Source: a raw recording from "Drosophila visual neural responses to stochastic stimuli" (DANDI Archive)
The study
The authors image neurons of the motion-detection circuit in the optic lobe of living fruit flies by two-photon microscopy during visual stimulation. They alter ion channel expression in single cell types to ask how the timing of inputs to the direction-selective T4 (light edge) and T5 (dark edge) cells sets speed tuning.

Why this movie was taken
It is one of many recordings from control and manipulated flies, collected to compare T4/T5 responses. By its label this female is a genetic control: cac RNAi transgene with no target cell type. T4 and T5 express GCaMP6f (brighter when calcium rises). Left: fluorescence. Right: dF/F against each pixel's 25th percentile in this clip, -100% black to +638.8% white, so no change is dark grey. The session included random gratings, but what was shown when in this clip is not stored. Clip 0 to 59.69 s, 195 frames, about 0.31 s apart, each averaging 4 raw frames (13 Hz assumed; the series header says 3 Hz); raw frames 1-780 of 12762. Scale not recorded; orientation uncertain. Stored frames appear motion-corrected; 74 raw frames were moved back, leaving black margins and possible jumps, so changes near edges may be artefacts. Horizontal stripes or uniform flicker are probably stray stimulus light. Bleaching is uncorrected. The recording was not chosen for its content and may be uneventful.

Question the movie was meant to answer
Does fluorescence in T4/T5 neurons of this control fly change during the clip, and if so where and when?

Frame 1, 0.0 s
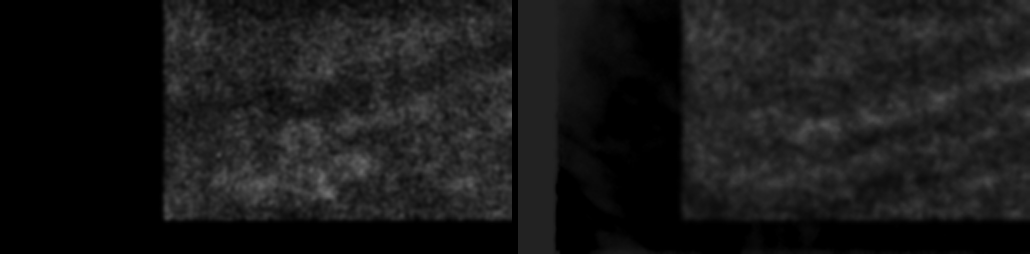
T4 and T5 neurons are where direction selectivity emerges in the fly's ON and OFF motion pathways. From other work, T4 dendrites in the medulla and T5 dendrites in the lobula compare fast and slower or delayed inputs from neighbouring points in space, so each cell responds best to one direction of edge motion. Their axons sort by preferred direction into the four layers of the lobula plate. Depolarisation opens voltage-gated calcium channels, and GCaMP6f brightens as calcium rises, over a fraction of a second. Cacophony (cac) is the main presynaptic channel of this kind, and knocking it down in an input neuron should alter the signals reaching T4/T5. This control fly carries the RNAi transgene without a target cell type, so input release should be normal, and the recording gives a reference response.

At the start the T4/T5 processes are dim, with a faint ring-like profile and a few slightly brighter patches in grainy neuropil, which suggests low calcium or little signal per frame. The oblique bands in dF/F can't yet be read as active layers: the image is strongly displaced by motion correction, so processes may be compared with the baseline of neighbouring tissue. No response can be claimed yet.

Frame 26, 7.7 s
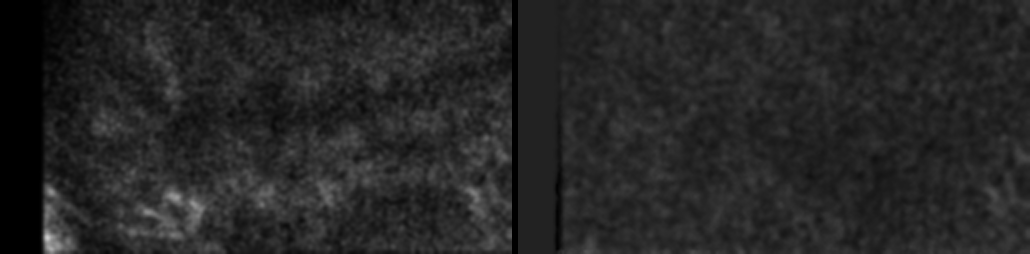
The T4/T5 processes mostly stay near their calcium baseline, after modest brightness early on. Once the tissue comes back into register by 2.5 s, two oblique neuropil bands stand out from a darker gap. These are probably T4/T5 layers, perhaps lobula plate layers, so banding is real anatomy even though the first dF/F bands remain unreliable. Both bands then dim over about five seconds, and dF/F is almost uniform by 7.7 s. Calcium clearance after early input would fit, but so would refocusing after the large movement, or bleaching. The looped fibres beside the neuropil stay bright with little dF/F, so their brightness probably reflects dense reporter or steady calcium.

Two exceptions are small. A curved process near the lower edge brightens at 5.2 s and is gone by 6.5 s, and another process at a far corner is brighter at 7.7 s. Brief local calcium entry is possible, but so are processes slipping into focus. Neither spreads along a layer, as responses shared by many neighbouring cells might.

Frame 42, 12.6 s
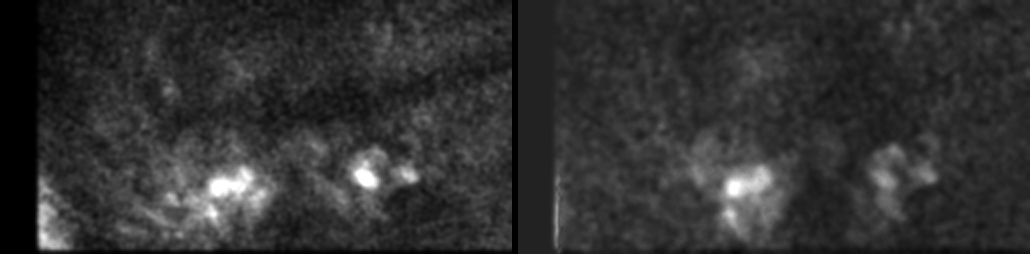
T4/T5 processes load with calcium at two sites in or beside the lower neuropil band, and a third response travels across the tissue between 11.7 and 12.6 s; these are the first convincing responses in the clip. The first group starts at 8.3 s, recruits neighbouring lumps along an oblique line by 9.2 s, is strongest near 9.5-10.5 s and weakens by 11.7 s, though one lump is bright again from 12.0 s. A small patch between the sites is active only around 8.9-10.5 s.

The travelling response begins as a diffuse cloud on the far side of the looped fibres at 11.7 s, is denser and nearer at 12.0 s, reaches the fibres at 12.3 s and fills the second group beside them by 12.6 s. It crosses nearly a quarter of the field's width in under a second while the looped fibres stay put, so tissue movement can't explain it. T4/T5 terminals map the visual field, so an edge moving through neighbouring receptive fields would fit. The stimulus isn't recorded, but a response runs inward in the same way at this clip time in two other control flies, which favours shared visual drive. The first group's several seconds of signal imply continuing or repeated input.

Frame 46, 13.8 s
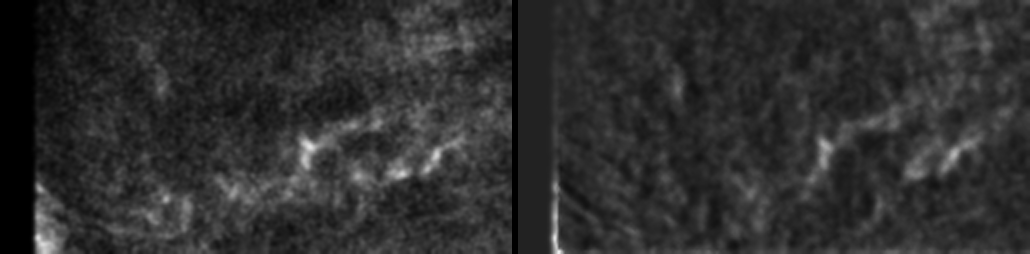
Calcium activity in T4/T5 processes moves on from the second group, beside the looped fibres, rather than simply ending. The group is still at its peak at 12.9 s, when its brightest spot has shifted to an adjoining part, then loses about half its dF/F by 13.2 s and keeps only a modest rise by 13.8 s. The kinked process between the two groups rises as the group falls and peaks near 13.5 s, so the travelling response has probably continued inward along neighbouring processes. The upper neuropil beyond is also mildly raised from 13.2 s. The first group, still bright at 13.2 s, fades over the next half second.

The looped fibres drift only slightly and stay recognisable, so gross tissue movement is not enough to explain the hand-over. A smaller change of focus still contributes at 13.8 s, when thin processes sharpen along the oblique band and their dF/F rises with them. The succession from the second group to the kinked process is therefore more secure than the fine oblique lines. An edge leaving one set of receptive fields and entering the next would fit, but that is a guess.

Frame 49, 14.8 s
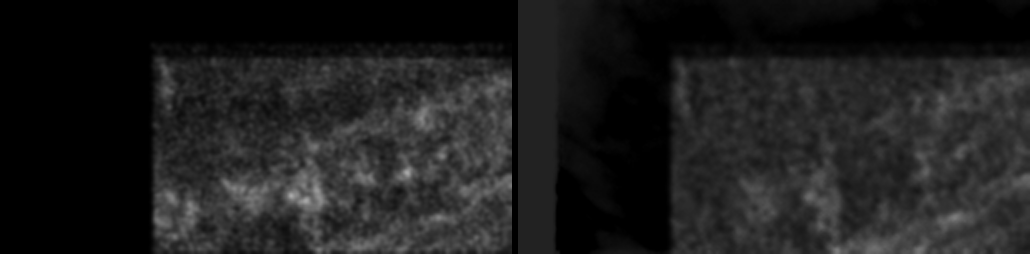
T4/T5 activity is waning, and the jump of the registered field in this interval adds uncertainty without hiding it. The field is displaced in two steps, sideways by 14.2-14.5 s and then vertically by 14.8 s, yet the looped fibres keep their place in the image. The jump could be a brief movement of the living brain or a slip of the stored motion correction; nothing in the recording decides between them. The black areas are tissue that was not sampled, not neurons falling silent.

The kinked process is still bright at 14.2 s and falls by about half by 14.5-14.8 s, while a broader patch just below it stands out. GCaMP6f can fall this fast once input stops, and a small slip in depth could contribute. The second group keeps a modest, nearly constant rise through the jump, having had the same level at 13.8 s when in register, so its residual response is probably real. The lower oblique band that emerges by 14.8 s lies near the sampled edge and could be displaced neuropil compared with the wrong baseline, so it is not a secure response.

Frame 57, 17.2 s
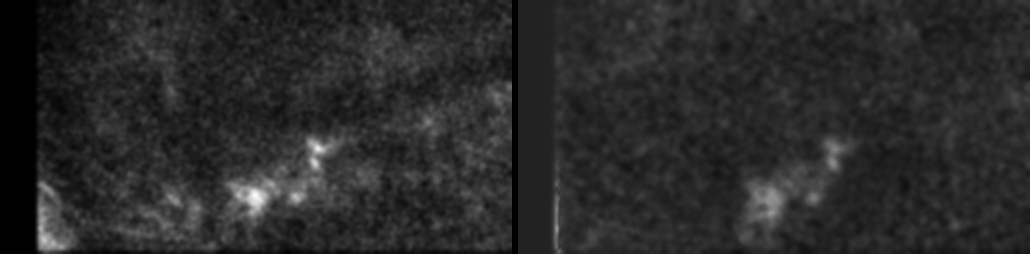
Calcium rises again in the second group of T4/T5 processes, beside the looped fibres, and this time the kinked process rises with it. The tissue is back in register by 15.7 s, with only a weak patch raised in the group. The kinked process is faintly up at 16.0 s and clear by 16.3 s; by 16.9 s it and the group form a continuous oblique string, and at 17.2 s the group's lower part is stronger still. GCaMP6f can rise faster than this, so the roughly one-second build-up suggests growing input or recruitment of neighbouring processes, perhaps columns sharing a visual drive.

The looped fibres hold their place with little dF/F, though they blur slightly at 17.2 s, so a small focus contribution remains possible. The kinked process now looks responsive, which weakens the earlier focus-only explanation. The lower oblique band of 14.8 s vanished on realignment, as expected of displaced neuropil. Elsewhere the neuropil stays near baseline.

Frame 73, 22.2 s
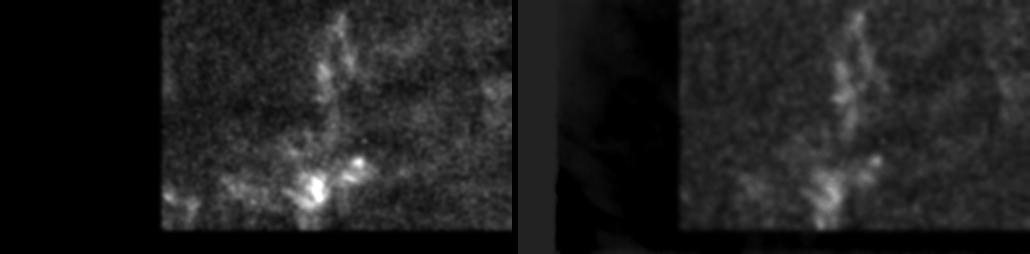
Neighbouring T4/T5 processes now load and clear calcium on different schedules. The second group's lower part falls by more than half from 17.2 to 18.8 s while the kinked process climbs to its own peak at 18.8 s; the lower part then recovers by 19.7 s, when the two rejoin as an oblique string. Their opposite changes fit repeated drive to processes with different receptive fields or preferred directions better than one shared pulse, though that is a guess. A patch in the upper neuropil band also rises from about 17.5 s, peaks at 19.4-19.7 s and wanes by 20.6 s, so the response is no longer confined to the lower band.

All of this then declines: the kinked process is nearly lost by 21.2 s and only part of the group remains faintly raised. The looped fibres hold their place, so falling calcium is the better explanation. A small spot at the far end of the lower band brightens meanwhile, but lies at the field edge.

A patch below the kinked process is already faintly up at 21.5 s, while the tissue is in register. The bright cluster there, and a new forked process seen from 21.8 s, stand out at 22.2 s after the field has jumped. The cluster's earlier start makes a real response likely; the forked process is less secure.

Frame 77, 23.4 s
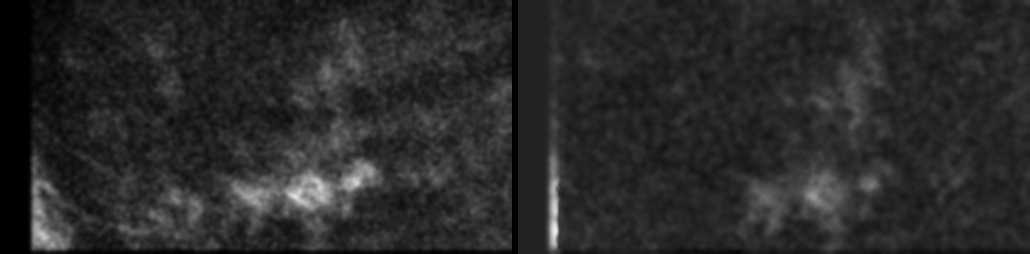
T4/T5 processes in the lower neuropil are probably responding across several neighbouring sites while the registered field returns to its usual position. The bright cluster and the forked process of 22.2 s keep their places as the field realigns by 23.1 s, so simple misplacement against the wrong baseline is unlikely for either. Calcium entry fits better, although a shift in focus is still possible.

The sites then diverge. The forked process falls by about half by 23.4 s, while the cluster persists with little net change and a patch next to it along the lower band is clearer at 23.4 s. A separate small patch beyond the cluster's other end is raised at 22.8-23.1 s and then nearly gone. Different receptive fields or preferred directions could produce such staggered activity, but that is a guess.

The fibres returning at the field edge, with a sharp dF/F strip, reflect tissue re-entering the sampled area, not a calcium rise. The 22.8 s frame mixes displaced and realigned tissue, so its timing is unreliable.

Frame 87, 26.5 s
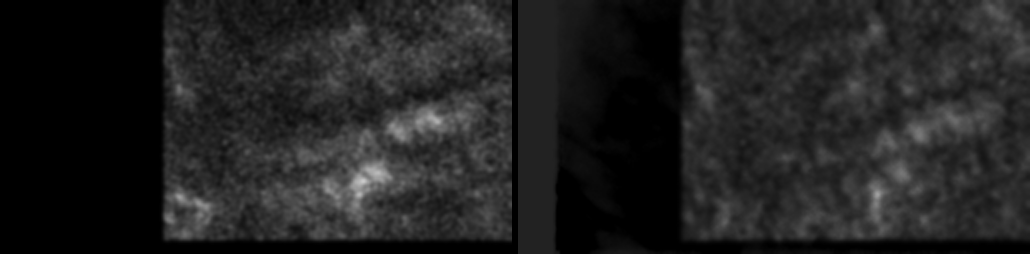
A second response travels inward through T4/T5 processes, past the looped fibres, while the lower neuropil stays active to about 25 s. It appears as a small spot far beyond the fibres at 23.7 s, becomes an oblique streak at 24.0 s, lies just beside the fibres at 24.3 s, and by 24.6-24.9 s has raised the second group and its neighbours. It takes the same direction as the 11.7-12.6 s response and crosses more than a third of the field's width in about 1.2 s. The looped fibres barely move meanwhile, so successive calcium entry in neighbouring columns is a better reading than tissue tilting through focus. Two other control flies show an inward run at the same clip time, which points to shared visual drive, probably a moving edge.

The forked process brightens again by 24.0 s, when fine fibres sharpen too, so refocusing may contribute there. The neighbouring cluster is strongest at 24.6-25.2 s and weakens by 25.8 s, when the forked process has become a diffuse patch.

Signal then appears farther along another oblique band, faintly at 25.8 s, before the field jumps at 26.5 s. The looped fibres keep roughly their place, so new calcium entry is plausible, but its strength at 26.5 s is insecure. The blank region was simply not sampled.

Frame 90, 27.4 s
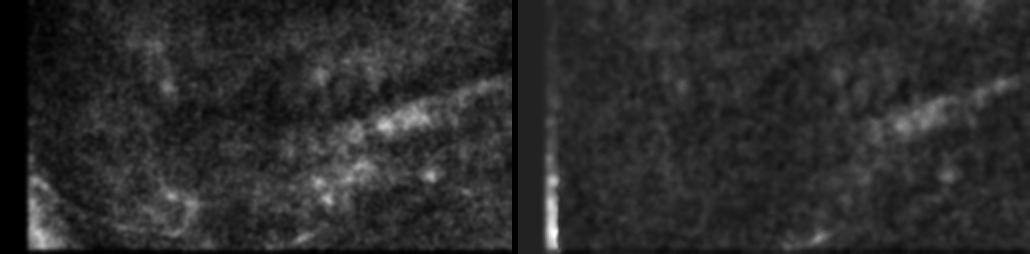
T4/T5 processes along the oblique band that brightened from 25.8 s are probably holding raised calcium. Their signal stays in place while the registered field is displaced and when it realigns at 27.4 s, so the strength I called insecure at 26.5 s now looks more credible. An adjoining stretch, toward the lower neuropil, joins most strongly at 26.8 s and weakens afterward, which fits neighbouring columns being driven briefly in turn, though that is a guess.

The lower neuropil processes return close to baseline dF/F by 27.4 s but remain visible in fluorescence, suggesting resting reporter signal after calcium falls; realignment could account for part of the drop. A small isolated spot beyond the band is clear at 27.1 s and weaker at 27.4 s.

Fine fibres sharpen at 27.4 s, so the band's thin extension and the process at the lower edge may simply have come into focus. The intense side strip is tissue re-entering the sampled area, not calcium entry.

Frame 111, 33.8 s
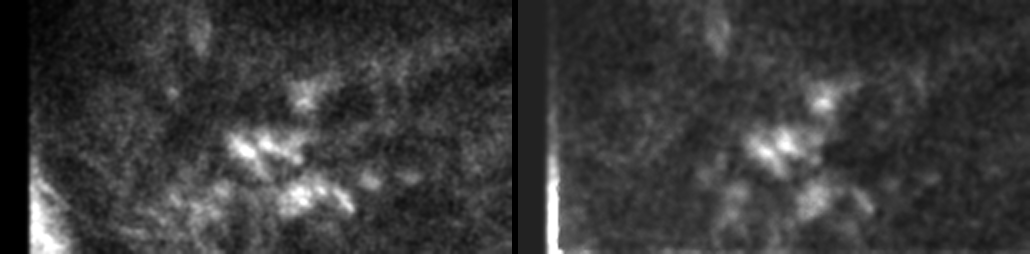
T4/T5 processes quieten, then a new travelling response enters from the upper neuropil. The oblique band's signal wanes slowly, still at roughly half its peak at 30.8-31.1 s, and is near baseline by 31.7 s. In fly photoreceptors GCaMP6f signals take 2-4 s to recover although the indicator's own off-rate is about 0.2 s (PMC5472182), so input probably waned or calcium cleared slowly. By 31.7-32.6 s most of the neuropil is at baseline, while the lower neuropil keeps its resting fluorescence.

A small lower patch is up at 32.9 s. A patch in the far upper neuropil follows by 33.2 s, an oblique string of spots leads from it toward the middle of the field at 33.5 s, and by 33.8 s a strong lumpy cluster lies farther along that line, with a spot behind it and a lower cluster with a hooked process. The onset is therefore staggered along a path, as a moving edge would recruit neighbouring columns. The looped fibres hold their place and remain recognisable beside the bright processes, so refocusing is a poor explanation. Most of the field stays dim, which argues against uniform stimulus light.

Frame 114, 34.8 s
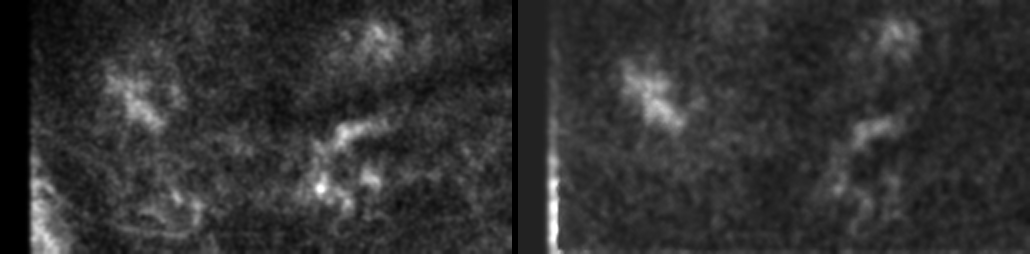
The travelling response keeps moving through T4/T5 processes, now outward past the looped fibres, opposite in order to the 11.7 and 23.7 s runs. The cluster of 33.8 s shifts along its path at 34.2 s while the spot behind it fades, becomes a streak of haze leading toward the fibres' far side at 34.5 s, and by 34.8 s the signal is a strong patch beyond them. The flare therefore moved on rather than slipping out of focus: the looped fibres stay within a small fraction of the distance travelled. Two other control flies show an outward run at nearly the same clip time, so a shared visual drive is likely, probably an edge moving the opposite way; the stimulus itself is not recorded.

Behind this front, a patch in the upper neuropil and a thin oblique process rise from 34.5 s and strengthen by 34.8 s. Calcium entry at these sites is plausible, since they build up over two frames with the fibres in place. The lower processes are bright in fluorescence with only modest dF/F, so much of their signal is resting reporter.

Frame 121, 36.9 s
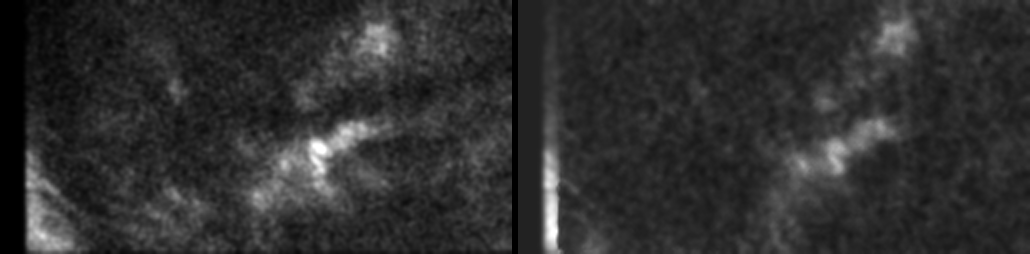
The travelling response leaves T4/T5 processes beyond the looped fibres, while other sites hold their calcium. The patch there is strong at 34.8-35.1 s, its haze reaches farther outward at 35.4 s, and little remains at 35.7-36.0 s. The direction continues the run from the upper neuropil, which in all spans more than half the field's width in just over two seconds. The looped fibres stay recognisable throughout, and the final fading fits calcium clearance after input ends.

The upper neuropil patch and the thin oblique process instead stay raised for about two seconds, implying continuing or repeated input. The oblique process dips at 36.3 s, then brightens and extends toward the looped fibres by 36.9 s, when the upper patch also strengthens and a small spot appears between them. The kinked process, active at 16-20 s, lights up again at the junction of this string, and the upper patch lies where one rose at 17.5-20 s. The same processes are therefore probably being driven again, perhaps by a repeated stimulus feature, though that is a guess.

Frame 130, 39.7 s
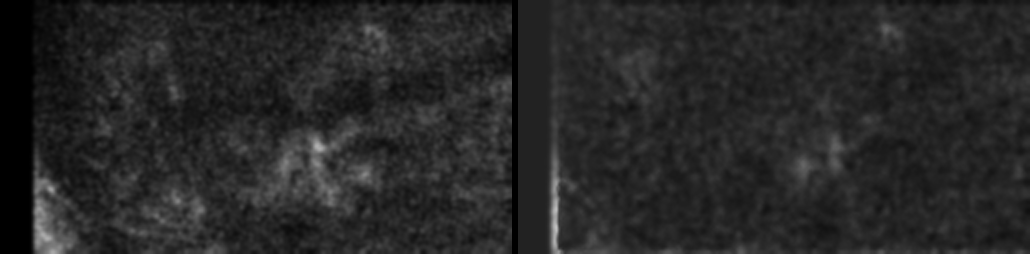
T4/T5 processes along the oblique string and in the upper neuropil patch hold raised calcium for about another second, then clear it over two seconds. Both are at or near their peaks at 37.2-37.8 s, with the looped fibres in place. The small spot between them is nearly gone by 37.8 s. The string's outer arm weakens first, to about half by 38.2 s, while its branch point, the kinked process, is still clearly raised at 38.8 s; the upper patch fades between these. The pattern at 38.8 s closely repeats that at 18.8 s, so the same set of processes has probably responded twice, about 20 s apart.

The decline is slower than the indicator's own off-rate, so input probably waned at the arm before the branch point, or calcium was cleared slowly. A stimulus leaving some receptive fields first would give this order, but that is a guess. The branch point still carries a modest rise at 39.4-39.7 s, so its visibility is not just resting reporter. A faint patch beyond the looped fibres appears only around 39.4-39.7 s and is not yet a secure response.

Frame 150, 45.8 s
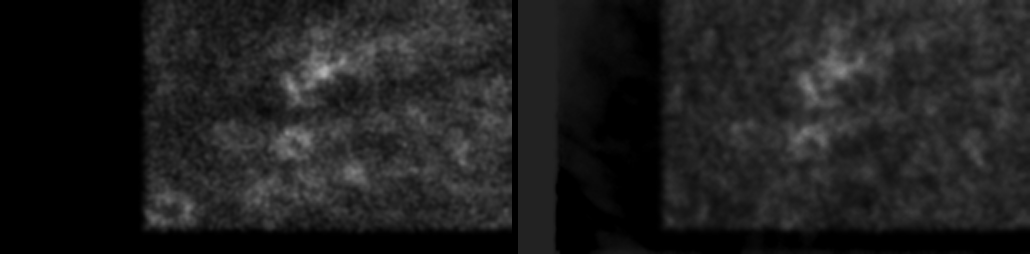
T4/T5 processes in the lower neuropil flicker briefly as they finish clearing calcium, stay quiet for about two seconds, and then new sites respond. The branched process still carries modest dF/F at 40.6 s, when an oblique process above it is briefly raised. Two adjoining patches lower in the band rise together at 40.9 s, weaken by 41.5 s, return weakly at 41.8 s and are gone by 42.8 s; dF/F is then nearly uniform to 44.6 s. The looped fibres stay recognisable, so brief renewed input followed by its end fits best. The faint patch of 39.7 s is not sustained.

At 44.9-45.2 s, processes farther along the lower band brighten, probably new calcium entry at other retinotopic positions.

At 45.8 s the registered field jumps. An oblique string in the upper band and a rounded patch below it now stand out, while the looped fibres' ring keeps roughly its place, so gross misregistration is unlikely. Calcium entry is plausible: another control fly shows a response in its upper neuropil at the same clip time. A depth change could still add to their brightness.

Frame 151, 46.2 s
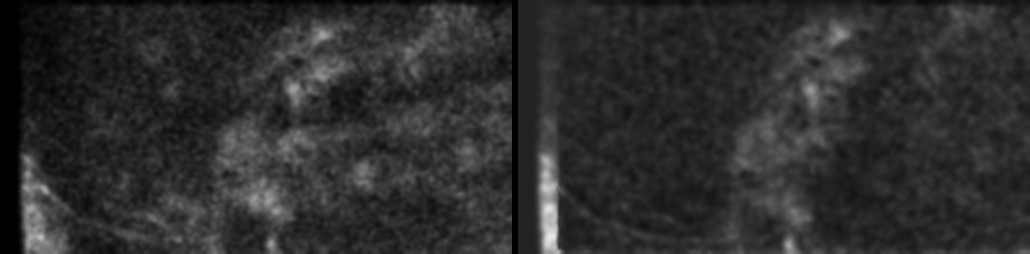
A travelling response is again crossing T4/T5 processes from the upper band toward the looped fibres. The oblique string of 45.8 s is still bright at 46.2 s, with its lower end in place although the sampled field has moved a long way, and the signal now extends ahead of it as a broad, uneven arc through the lower neuropil to a small spot at the edge. The centre of the activity has shifted toward the looped fibres by several per cent of the field's width in one frame, and the rounded patch below the string has merged into the arc. The direction matches the outward run of 33.2-35.4 s.

Neighbouring columns recruited in turn by a moving edge would explain this, and another control fly shows a similar shift at the same clip time, but the stimulus is not recorded. The looped fibres' ring is dimmer and partly overlaid, yet keeps its place; fine fibres beside it sharpen with raised dF/F, so some depth change may exaggerate the arc. The mild rise across the neuropil at 45.8 s has largely gone, so it was probably not a widespread response. The intense side strip is tissue re-entering the sampled area.

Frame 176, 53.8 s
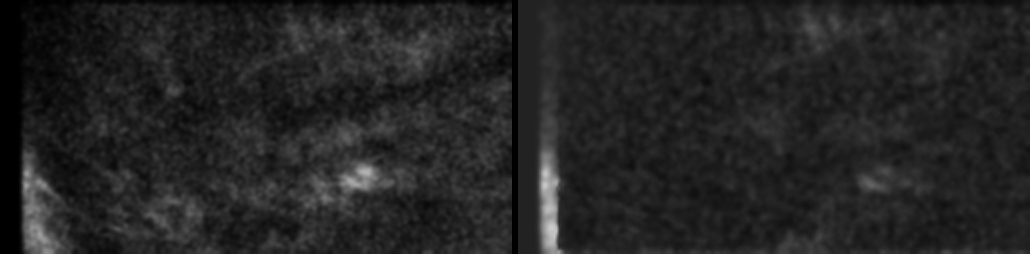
The travelling response completes its outward run through T4/T5 processes, then activity settles in the lower neuropil for a few seconds and shrinks to one small site. The arc lies nearest the looped fibres at 46.5 s, breaks into spots at 46.8 s, becomes a patch beyond the fibres at 47.1 s and is farther out at 47.4 s before fading. The patch at 47.1 s overlaps the one at 34.8 s, and the fibres hold their place, so successive calcium entry fits better than refocusing. Outward runs at the same clip time in two other control flies support shared visual drive.

An oblique stretch of the lower band starts with a spot at 46.8 s, is strongest at 48.0-49.5 s and is reduced mainly to its outer part by 49.8 s; its outer part overlaps the band active at 26-31 s. A separate patch nearer the looped fibres is clear at 48.9-49.5 s, weakening at 49.8 s. Both are low by 51.4 s. Neighbouring columns driven in turn are plausible, but that is a guess.

A compact, forked process below the stretch rises from 50.8 s, peaks near 52.0 s at nearly twice its baseline fluorescence and is still modestly raised at 53.8 s. It lies at the site of the first group's outer lump, so renewed calcium is likely, with some resting reporter. Most other processes stay quiet.

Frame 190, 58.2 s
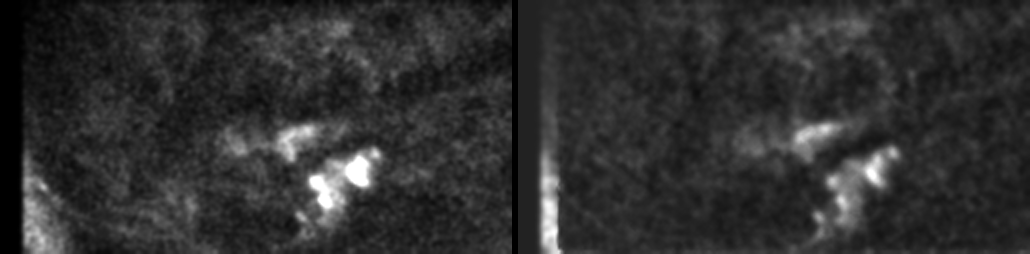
T4/T5 processes in the lower neuropil quieten, then a group of neighbours loads with calcium within about a second, among the strongest responses in the clip. The forked process is still raised at 54.5-54.8 s, then fades almost to background by 56.6 s, which fits waning calcium, with some defocus because fine fibres also soften.

The new group starts at 56.9 s, and by 57.5 s two intense lobes and a hooked process stand out, one lobe where the forked process lay. The lobes take the same places and shapes as the first group of 8.3-12.9 s, so the same processes have very probably been driven again, after about 48 s. They hold at 58.2 s, when an oblique process toward the upper band becomes strong after a fainter start at 57.5-57.8 s, and the upper neuropil rises weakly. This staggered recruitment suggests a shared visual drive reaching neighbouring columns or layers in turn. Two other control flies also repeat their 9-11 s pattern about 48 s later, so a repeating stimulus is likely, though none is recorded. The looped fibres blur by 58.2 s but stay in place, so the later spread is only a little less secure.

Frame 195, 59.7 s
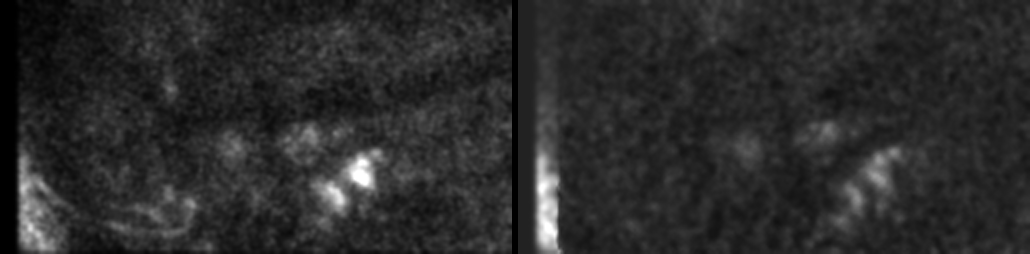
T4/T5 processes clear calcium at different rates, and the two lobes in the lower neuropil outlast their neighbours. The oblique process nearer the upper band loses its sharp form by 58.5 s, while an adjoining patch on the looped fibres' side strengthens to a peak at 58.5-58.8 s. The upper neuropil patch also strengthens then and is nearly gone by 59.7 s. The adjoining patch stands where a small patch was active beside the first group at 8.9-10.5 s, so not only the lobes but their companion sites recur, again about 48-49 s later. Repeated, staggered input to neighbouring columns or layers would produce this, probably from a repeating visual stimulus.

The hooked process fades, and the lobe nearer the looped fibres falls by more than half while its partner loses only about a third of its peak dF/F by 59.7 s. Different clearance or input that ends at different times could explain the contrast, and the partner's long signal suggests input continued while waning.

The looped fibres are clear again at 59.7 s and never leave their place. The lobes persisting through this supports real calcium entry there, while a slight change of focus may account for part of the oblique process's early blurring.

